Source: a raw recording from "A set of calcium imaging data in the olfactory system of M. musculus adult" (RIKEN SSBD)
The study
In vivo two-photon GCaMP imaging of the adult mouse olfactory system, from sensory neurons to mitral/tufted (M/T) cells, comparing activity during nasal airflow and during odors at several dilutions.

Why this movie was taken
It is one trial of a concentration series (butyric acid, 'Hex' and blank trials). The odor here is butyric acid 1:300, inferred from the file label. The mouse is alive and tracheotomized, with artificial sniffing, one cycle per 0.6 s (inferred). GCaMP3 (brighter when calcium rises) reports M/T cells, inferred to be dendrites in glomeruli. Both panels show the same 509 x 24 µm strip, 0.66 µm per displayed pixel. Top: fluorescence, fixed contrast, lightly smoothed. Bottom: dF/F against the mean of 48-53 s, 4 µm blur: black no change, red +30%, yellow +80%, white +150% or more, blue -25%, cyan -50%. 207 frames, 0.106 s apart, each the mean of 3 scans, cover 48.0-69.8 s of a 73 s recording. Stimulus times are not recorded; onset near 55 s is inferred from other trials and offset is unknown. There is no breathing trace and no motion, bleaching or detector-offset correction, so movement can mimic signal. The trial was not chosen for its content and may be uneventful.

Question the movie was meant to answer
Does M/T cell calcium change around the inferred odor time, and if so where along the strip, in which direction and with what time course?

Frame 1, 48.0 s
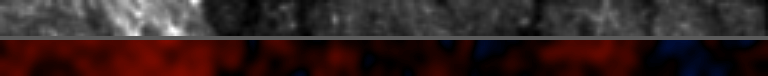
Mitral and tufted cells carry the olfactory bulb's output. Each principal apical dendrite usually branches into a tuft within one glomerulus, where sensory axons expressing a single odorant receptor release glutamate onto it. Periglomerular and short-axon cells inhibit the axon terminals and tufts, and granule cells inhibit the lateral dendrites, so an odor can excite some glomerular outputs and suppress others. Airflow alone can also drive activity, since sensory neurons elsewhere have been shown to respond to mechanical stimulation. Artificial sniffing fixes that rhythm, and butyric acid will test what odor adds to it.

The strip probably crosses several glomeruli. GCaMP3-filled processes form a bright, obliquely streaked neuropil near one end, bounded by a dark gap that may be a glomerular border, a vessel or unlabelled cells. The remaining neuropil is dimmer and mottled; resting brightness mixes indicator level, dendrite density and calcium, so it does not rank activity.

Before the inferred odor, the tissue is not silent: dF/F is modestly raised, roughly 10–15%, across the bright neuropil and less in a patch of the dimmer region, with almost no change near the opposite end. Spontaneous or sniff-driven calcium could explain this, as could movement; one frame covers only part of a sniff.

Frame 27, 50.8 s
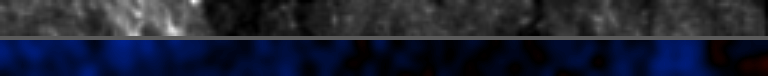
Separate territories of M/T dendrites are already rising and falling once per 0.6 s sniff before the inferred odor, as airflow-driven input arriving glomerulus by glomerulus would produce. The bright neuropil swings between about +12% and −13%, peaking at 48.5, 49.2, 49.7 and 50.3 s. A sharply bounded patch about 35 µm wide near the opposite end peaks at 48.2, 48.8 and 49.4 s, the last at +13%, while the bright neuropil is low. The patch then loses amplitude and sinks to about −10% by 50.8 s, so a slower change in its input or excitability rides on the rhythm. It is probably part of one glomerulus, its tufts sharing receptor-specific input.

The different phases argue against one uniform brightness shift, and the processes move less than 0.1 µm sideways with the sniff, though slight axial movement remains possible. The dips need not mean inhibition: the baseline average includes these peaks, so calcium decaying between bursts also reads as negative. Any odor response must exceed or outlast these swings.

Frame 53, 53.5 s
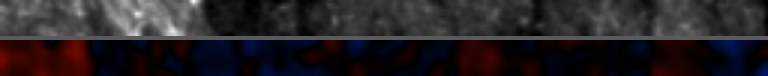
M/T dendrites keep cycling with every sniff before the inferred odor, which makes airflow drive likely. Each territory holds its own phase: the streaked neuropil peaks first, the tufts at the adjoining edge follow by about 0.07 s, and the patch near the far end follows by about a quarter of a second. The streaked neuropil swings by about ±12%, the edge tufts by ±6–7% and the far-end patch by about ±5%. Breathing-related axial movement could recur at the same rate, but it would have to produce separate phases in neighboring tissue that holds its place sideways.

The earlier notes treated the bright end as one unit, but it contains at least two: by 53.5 s the edge tufts are still raised, to about +10%, as the streaked neuropil has already fallen to baseline, and their border is sharp. They are probably neighboring glomeruli with different receptor input. A small mid-strip patch brightens weakly at 52.9 and 53.4–53.5 s, by about 5–10%, a first sign that it too receives occasional input. Nothing is sustained.

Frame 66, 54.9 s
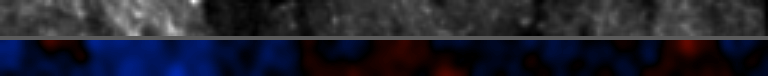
The M/T dendrites still follow the sniff, with each territory keeping its own phase, and odor adds nothing clear by 54.9 s. The streaked neuropil peaks at 53.9 and 54.5 s, and the neighboring edge tufts at 54.0 and 54.6 s, about 0.1 s later in each cycle. The far-end patch is lowest, near −8%, at 53.9 and 54.5 s, just when the streaked neuropil peaks, and rises again at 54.9 s.

Airflow activating receptor inputs at different latencies, with local inhibition shaping each burst, could probably produce these offsets. The bright tissue swings between about +12% and −13% within 0.3 s. That does not demand movement: GCaMP3 signals elsewhere fall in about 0.2 s (222 ms in beating heart cells, PMC4630588), and the processes shift less than 0.1 µm sideways. Axial movement is not excluded. The dips mark calcium falling below an average that contains the bursts, so they do not establish inhibition.

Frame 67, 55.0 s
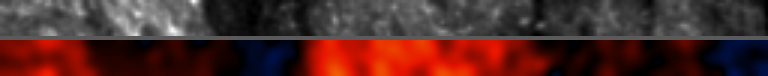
M/T dendrites across the middle of the strip take up calcium almost together, the first clear candidate for a butyric acid response. Between 54.9 and 55.0 s, dF/F there jumps from near baseline to roughly +20–40% over about 155 µm, starting sharply at the dark gap. That is broad for one mouse glomerulus, so two neighbors may share it. Probably receptor axons release glutamate in a synchronized burst, depolarizing the tufts and opening voltage-gated calcium channels and NMDA receptors.

The mottled texture brightens in place and the dark gap stays near or slightly below baseline, which argues against a uniform brightness shift, though axial movement is not excluded. The streaked neuropil only recovers from its trough to just above baseline, as its sniff phase predicts, and the far-end patch is barely raised. The edge tufts reach about +20%, above every earlier sniff peak and at a phase when they have usually only just left their trough, so odor is probably driving them too. One frame cannot yet separate a sustained response from a single large sniff burst.

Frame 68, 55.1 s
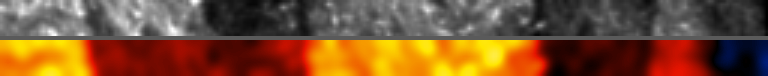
M/T tufts in at least two separate territories are now strongly excited, making a butyric acid response much more likely than an unusually large sniff burst. Within 0.1 s, dF/F climbs from about +30% to +60–80% across the middle and from about +20% to +65% in the edge tufts, far beyond the roughly ±5–15% airflow swings. The edge tufts' early rise at 55.0 s therefore looks like the start of this response, not merely a phase advance.

The excitation stops sharply at the streaked neuropil, which reaches only about +15%. Movement is unlikely to double one territory's rise and spare its neighbor along so clean a border; neighboring glomeruli with differently tuned receptor input would explain it. The 35–40 µm patch just inside the far end, the one that cycled at its own phase before odor, joins at about +25%, already above its airflow peaks, while the strip's far end stays slightly negative. The dark gap's small rise may be scattered light. Whether the calcium outlasts one sniff remains open.

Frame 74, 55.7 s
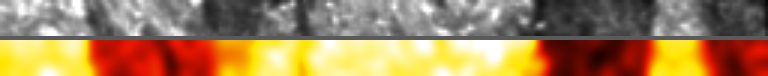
M/T tufts are now holding and adding calcium past one full 0.6 s sniff, so a sustained butyric acid response is well supported. The middle territory climbs fast to about +100% by 55.2–55.3 s, then slowly to about +120–140%, consistent with repeated glutamate bursts outpacing calcium clearance and GCaMP3 decay. The edge tufts sag to about +75% at 55.4–55.5 s and rebound past +100% by 55.7 s, probably a second sniff's input on a raised baseline.

Recruitment is staggered. The territory inside the far end reaches about +75%, well beyond its airflow range. A mottled patch within the dark gap goes from about +15% to above +100% with its texture brightening, so it holds responsive dendrites, and scattered light no longer explains its rise. The gap's darkest part could still be contaminated.

The streaked neuropil peaks near +40% at 55.4–55.5 s and slips back. In this strip's blank trial it also rises, by about 20%, so this small rise is not clearly butyric acid. The dim territory beyond the middle stays near +15%. The far end leaves its flat pre-odor level and reaches about +20%, roughly one sniff after the others, so its excitation is probably real but delayed.

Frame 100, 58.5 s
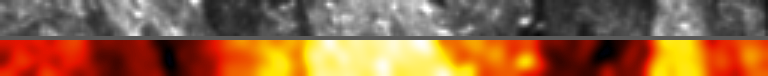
The M/T tufts now separate by time course: some adapt steadily while neighbors hold their calcium. The middle territory splits along a clean oblique border. About 85 µm near the dark gap stays at roughly +110–140% through 58.5 s, but the remaining 60–65 µm gives smaller sniff peaks each time, from about +130% at 56.0 s through +100% and +80% to +50–55% at 58.5 s. That supports two glomeruli sharing the initial burst. The territory inside the far end holds about +80%.

The edge tufts follow every sniff, swinging between peaks that fall from about +90% to +70% and troughs that fall from +60% to +30%. Receptor adaptation and feedback from periglomerular cells onto axon terminals could probably curb some glomeruli more than others; persistence over 3 s implies continuing input where calcium stays high.

The far end climbs to about +55–60% by 56.9 s, then eases to +40–50%, so odor excites it late. The streaked neuropil slides from about +35% peaks to +14–17%, with troughs near baseline. Its peaks now come about half a cycle away from their pre-odor phase, while the edge tufts and the mottled gap patch keep theirs, so the timing of its input or inhibition has changed.

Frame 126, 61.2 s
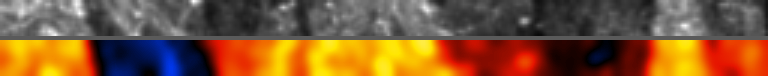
The responding M/T tufts still receive input about 6 s into the response, but most territories slowly adapt. From one sniff average to the next, the middle glomerulus near the dark gap falls from about +115% to +80%, its neighbor across the oblique border from about +45% to +25%, and the territory inside the far end from about +80% to +65%. The gradual decline suits receptor adaptation or presynaptic inhibition better than abrupt odor offset.

The edge tufts do not join it. They burst on every sniff, with peaks growing from about +70% at 58.8 s to +85% at 60.6 s above troughs near +35–40%, then +66% at 61.1 s. Their input is therefore recovering or facilitating slightly while their neighbors fade.

The streaked neuropil oscillates by about ±8–9% in opposition to the edge tufts, around an average near zero. In the blank trial its average stays raised by 10–15% here, so butyric acid may be suppressing it. A narrow bundle within it reads lower still, near −18% at the troughs. The processes shift less than 0.3 µm sideways, so this is probably a dendritic bundle with its own calcium level. Suppressed M/T calcium usually accompanies reduced glutamate input in other mice (PMC8059884), so lateral inhibition need not be the cause.

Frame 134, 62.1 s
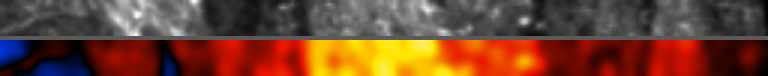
Several M/T territories now lose their excitation within a second, suggesting that butyric acid has ended or is clearing; in the blank trial of this strip, tissue that had changed also switches back at about 61.2–61.5 s. The edge tufts collapse from about +63% to +22% by 61.5 s and reach slightly below baseline by 62.0 s, with no peak at 61.7 s, when their next sniff burst was due. Sensory input has probably dropped, leaving calcium extrusion and GCaMP3 unbinding to set the fall, whose time constant is about 0.4 s.

The far end falls to about +7%, and the territory just inside it from about +70% to +25%. The mottled gap patch gives one more burst, to about +60% at 61.7 s, then drops to +25%.

The middle glomerulus still sits near +75%, perhaps because its receptors respond to residual odor. Its neighbor across the oblique border rises from about +21% to +40%, and the streaked neuropil from about −6% to +15%. Part of each rise is the sniff, but the average over whole sniffs rises too, by about 10%. A small off-response is therefore likely; weakened lateral inhibition and changed airflow at the valve switch are possible causes.

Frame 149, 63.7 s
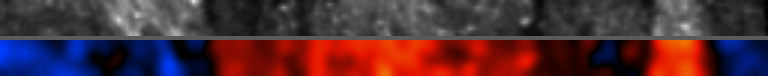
The M/T territories now part ways as the response fades. The middle glomerulus declines from about +75% to +30% over 1.6 s and its neighbor from about +40% to +20%, both with small sniff ripples. That is slower than GCaMP3 decay alone would usually give, so some receptor input, perhaps from residual odor, probably continues.

The territory just inside the far end still fires in time with the sniff: it peaks near +40–45% at 62.4, 63.0 and 63.7 s and falls to about +15–20% between. Its drop to about +25% by 62.1 s was therefore at least partly a sniff trough, and airflow has evidently not stopped.

The edge tufts instead settle near −15%, with a sniff ripple of only about 1% against 6–7% before odor, and the far end sinks to about −8%. If airflow normally keeps some calcium in these dendrites, losing that drive would lower them in just this way. Adaptation of the sensory neurons is a good candidate, since glomerular habituation after a 30 s odor was traced to the nose (PMC4585128); lingering periglomerular inhibition is another. A thin oblique dendrite among the edge tufts stays brighter than its surroundings until about 62.3 s before fading, so it probably clears calcium more slowly.

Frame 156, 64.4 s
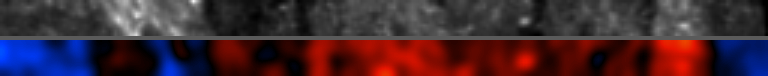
The M/T tufts still divide into airflow-driven and quiet groups, and consecutive frames now cover one whole sniff. The territory just inside the far end falls from about +37% to +13% by 64.0 s, then climbs back to about +35% at 64.2–64.3 s. Airflow therefore still reaches its receptor axons, and their glutamate bursts probably reload its dendrites with calcium each cycle.

The edge tufts stay near −15%, with no clear burst at any phase, so the near-loss of their earlier rhythm is real. Weakened receptor drive or persistent periglomerular inhibition could explain this. Their processes have moved less than 0.2 µm sideways, although a slight focus shift cannot be excluded.

The middle glomerulus eases from about +30% to +18%, as expected for slowly fading input, with a small sniff peak near 64.0 s on the way. The mottled patch in the dark gap drops, recovers to about +15–18% by 64.1–64.2 s, then drops again, while the adjoining streaked neuropil does the opposite. These opposite phases have held since early in the odor response, and sideways movement is too small to create them, so they probably reflect input or inhibition arriving at different times; neither is shown directly.

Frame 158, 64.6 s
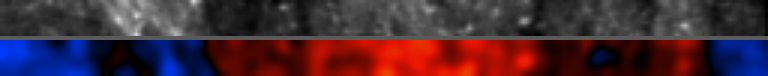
The territory just inside the far end is in the falling part of another sniff cycle, as its dendrites clear the calcium from the last airflow burst. It drops from about +25% to +12% in 0.2 s, reaching this trough about 0.6 s after the one at 64.0 s. Its bright puncta dim in place, which fits a calcium change, and the fall is no faster than GCaMP3 can follow.

The middle glomerulus's neighbor across the oblique border does the opposite, rising from about +12% to +23% until the border nearly disappears. Airflow probably drives these two territories at different phases. This ripple is about as large as the neighbor's rise at odor offset, but that earlier rise also lifted the average over a whole sniff, so it was more than a sniff peak.

The middle glomerulus edges up from about +18% to +25%, a small sniff burst on its slow fade, and the edge tufts remain near −16%.

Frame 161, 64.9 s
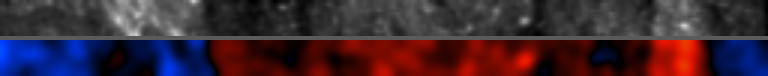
The dendrites in the territory just inside the far end reload with calcium on schedule, so airflow is still driving them well after the odor response faded. dF/F climbs from about +12% to +34% by 64.8 s, then starts to ease at 64.9 s. That peak falls about 0.6 s after the one at 64.2–64.3 s. The rise stops sharply at both edges while the dim territory beside it and the far end barely change, which fits receptor-specific input to one glomerulus, although local axial movement is not excluded.

The middle glomerulus declines from about +24% to +13% as the far territory rises. Its neighbor still gains a little, to about +27% at 64.7 s, before falling to +15%, so it peaks 0.1–0.2 s after the middle rather than with it. The middle's earlier pause was probably a small sniff peak on the fading response. A bright punctum at the neighbor's far border stays near +25–30%, so calcium is not falling equally everywhere.

The edge tufts lift only from about −16% to −12% at 64.7 s, the phase of their old burst, and sink back.

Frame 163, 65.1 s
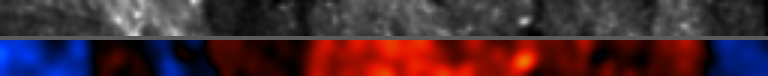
The middle glomerulus reloads with calcium, so the fading odor response has not left it without input. Its tufts climb from about +13% to +26% in 0.2 s, starting sharply at the dark gap. The neighbor across the oblique border has only begun to follow, at about +18%, while the punctum at its far border already rises from about +25% to +40%; it may be a dendritic varicosity or a small cell body with its own input. This comes about 0.6 s after the middle's last maximum near 64.5–64.6 s, supporting a sniff-locked burst that the slow odor decay had partly masked. Clean air or residual butyric acid carried by the sniff could drive it.

The territory just inside the far end clears calcium in opposition, dropping from about +27% to +13%, so the groups keep different sniff phases. These opposed changes rule out a strip-wide brightness shift, but not local axial movement. The edge tufts stay near −15%, between the small lifts expected from their old rhythm.

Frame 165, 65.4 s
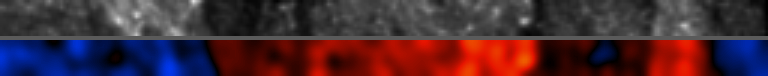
The middle glomerulus passes its sniff peak before its neighbor across the oblique border. The middle tufts ease from about +26% to +17% by 65.4 s, while the neighbor's dendrites gain calcium from about +18% to +29% by 65.2 s and +31% at 65.4 s. The punctum at the neighbor's far border stays near +40%. This lag of about 0.2 s supports separate receptor inputs, with later axon activation or slower clearance in the neighbor; one cycle cannot decide which.

The territory just inside the far end bottoms near +11% at 65.2 s, about 0.6 s after its last trough, then refills to about +24% in 0.1 s. Airflow is probably still driving it every sniff.

The streaked neuropil sinks from near baseline to about −6%, within its usual swing. The edge tufts rise slightly, from about −16% to −12%, once more at their old sniff phase, so a trace of airflow drive probably reaches them.

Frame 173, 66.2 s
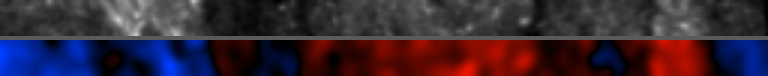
The middle glomerulus and its neighbor across the oblique border repeat their lag in a second sniff cycle, which favors later sensory input to the neighbor over slower calcium clearance. At 65.7 s the middle tufts are refilling, from about +11% to +17–19%, while the neighbor's dendrites are still at their trough near +16%; the neighbor then climbs to about +34% by 66.0 s as the middle eases. At 66.2 s the middle again turns upward first. The middle's peak is lower than in the last cycle, so its odor-evoked excitation is probably still fading beneath the airflow bursts. The neighbor's is slightly higher, so its input is holding or growing.

The territory just inside the far end peaks near +33% at 65.5 s, falls to about +8% by 65.8 s and reloads to about +27% at 66.0–66.1 s, still once per sniff. The mottled gap patch dips at 65.7 and 66.2 s as the streaked neuropil rises, the same opposite phase as before. The edge tufts stay near −11 to −15%, lifting by only 3–4% once per sniff.

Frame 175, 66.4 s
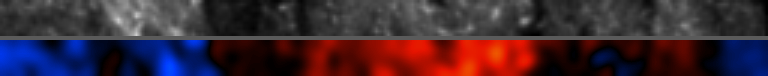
The neighbor across the oblique border now carries the larger sniff burst of the middle pair. Its dendrites gain calcium from about +18% at 66.2 s to +31% at 66.4 s, with elongated processes inside it brightening in place. The middle tufts rise only from about +10% to +16–17% by 66.3–66.4 s, and the part nearest the dark gap has already stopped rising while the neighbor keeps climbing. This third cycle repeats the lag and supports later sensory input to the neighbor. The neighbor is still climbing at a level close to its last two peaks, so its activity is not fading with the middle's; airflow, varying from sniff to sniff, or residual odor could be driving it.

The territory just inside the far end clears calcium from about +20% to +7%, mostly within 0.1 s, on schedule for its trough. GCaMP3 can follow a fall of this size, so movement is not needed to explain it. The edge tufts stay near −15%, at the low part of their faint rhythm.

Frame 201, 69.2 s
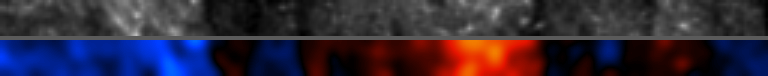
The glomerulus across the oblique border from the middle one is excited anew, building with each sniff well after the main odor response faded. Its dendrites peak at about +44% at 66.5 s, +52% at 67.2 s, +56% at 67.8 s and +61% at 69.0 s, and the troughs climb from about +23% to +33–38%. The dendrites brighten in place and the border stays sharp as the middle tufts cycle between about +5% and +20%, so this input is local. The blank trial shows no such rise, while this glomerulus also rises again after odor in the 'Hex' trials, most after the strongest. That makes an odor aftereffect likelier than spontaneous drive. Sensory neurons recovering from adaptation while residual odor lingers, release from inhibition or external tufted cell amplification could each explain it.

The territory just inside the far end cycles between about −3% and +20%, its average sinking to near zero, so its residual excitation is probably gone. The edge tufts still average about −13%, but small bursts of 3–4% return on each sniff at their old phase. The streaked neuropil drifts down to about −12% on average; suppression or a slight focus change could explain that.

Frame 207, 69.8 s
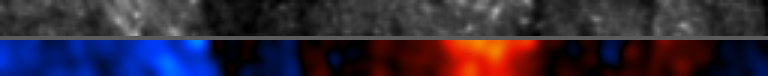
The glomerulus across the oblique border is still excited in step with the sniff. Its dendrites rise from about +33% at 69.3 s to +61–66% at 69.5–69.6 s, the largest burst of this late series, then clear to about +38%. External tufted cells could amplify or entrain to this input, but free-running bursting looks less likely. The middle tufts peak earlier, near +19% at 69.4 s, so the lag of about 0.2 s persists.

The territory just inside the far end swings from about −3% to +15%, so its odor excitation has gone while airflow drive remains. The edge tufts lift from about −15% to −5% at 69.5–69.6 s, together with the neighbor's burst and about 0.2 s after the streaked neuropil's own small peak. Such lifts have recurred on recent sniffs at the phase the edge tufts kept before and during odor, so airflow drive is probably returning to them.

Overall, butyric acid probably excited a subset of glomeruli for about 6–7 s, with different adaptation and aftereffects; inhibition remains unproven.

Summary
Mitral/tufted (M/T) dendrites receive glutamate from sensory axons in glomeruli, each normally dedicated to one receptor, while local interneurons shape this input. Before odor (48–54.9 s), dF/F in separate territories swung by about ±3–13% at different phases of a 0.6 s rhythm, probably airflow-driven. From 55.0 s, the middle pair and edge tufts took up calcium almost together, reaching +60–80% at 55.1 s and +100% or more by 55.7 s. The territory inside the far end and the dark-gap patch followed within a few tenths of a second, and the far end about one sniff later, reaching +55–60% by 57 s. The streaked neuropil responded little more than in the blank trial. The middle glomerulus held about +110–140% until 58.5 s, while its neighbor fell sniff by sniff to about +50%. The edge tufts kept bursting on every sniff, between about +35% and +85%, then collapsed between 61.2 and 62.0 s. The middle faded over several seconds. Sniff-paced activity persisted in several territories, and the middle's neighbor built up again from about 65 s, to peaks of +61–66% by 69.6 s.

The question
Yes for where, direction and time course; exact timing to the valve stays open. M/T calcium changes near the inferred odor time: the 54.9, 55.0 and 55.1 s frames show a steep, spatially selective rise, and 55.7–61.2 s show it lasting many sniffs. The increases are in the middle pair, edge tufts, dark-gap patch, territory inside the far end and far end. In the blank trial of the same strip these stay within about ±10% of baseline, so odor is the likely cause; 'Hex' excites the streaked neuropil instead and lowers the edge tufts. The blank does change about 15–20% in the streaked neuropil and −10% in the dim region, so small responses there cannot be credited to butyric acid. Excitation drops from 61.2 s, and the blank switches back at about 61.2–61.5 s, which suggests odor offset near then. Later decreases, mainly in the edge tufts and streaked neuropil, are absent in the blank, but loss of airflow drive, inhibition and slight focus change are not separated. Each condition was compared as single trials, and the latency from the valve is unknown.

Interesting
1. The middle's neighbor is excited again after the odor, in step with the sniff. The blank shows no such rise, and the same glomerulus rises again after 'Hex', most after the strongest dilution, so an odor aftereffect is likely and spontaneous drive is not. Recovery of adapted sensory neurons while residual odor lingers, disinhibition or external tufted cell amplification could cause it. Recorded valve times, longer recordings, sensory-axon imaging and GABA receptor block would test this.

2. The edge tufts nearly lose their airflow rhythm after the odor, from about 6–7% to 1%, as their calcium settles near −15%; the rhythm then returns gradually, to about 4%, at its old phase. 'Hex' lowers the same tufts to −10 to −17% with a similar loss of rhythm, but during the odor. This suggests that about −15% is their level without airflow drive. The loss and partial return are fairly certain; sensory adaptation (shown for habituation after longer odors, PMC4585128) or presynaptic inhibition is a guess. Imaging axons and tufts together under GABA-B block would separate these.

3. Odor changes sniff timing selectively. During butyric acid the streaked neuropil, the middle and its neighbor peak about half a cycle from the pre-odor airflow phase, while the edge tufts and dark-gap patch keep theirs. Afterwards the middle leads its neighbor by 0.1–0.2 s. In the blank the streaked neuropil, edge tufts and middle keep one phase throughout. The shift is convincing in this trial; diverse glutamate input timing, as seen elsewhere (PMC8059884), is a likely cause. Recorded airflow, varied sniff rates and glutamate sensors would test it.

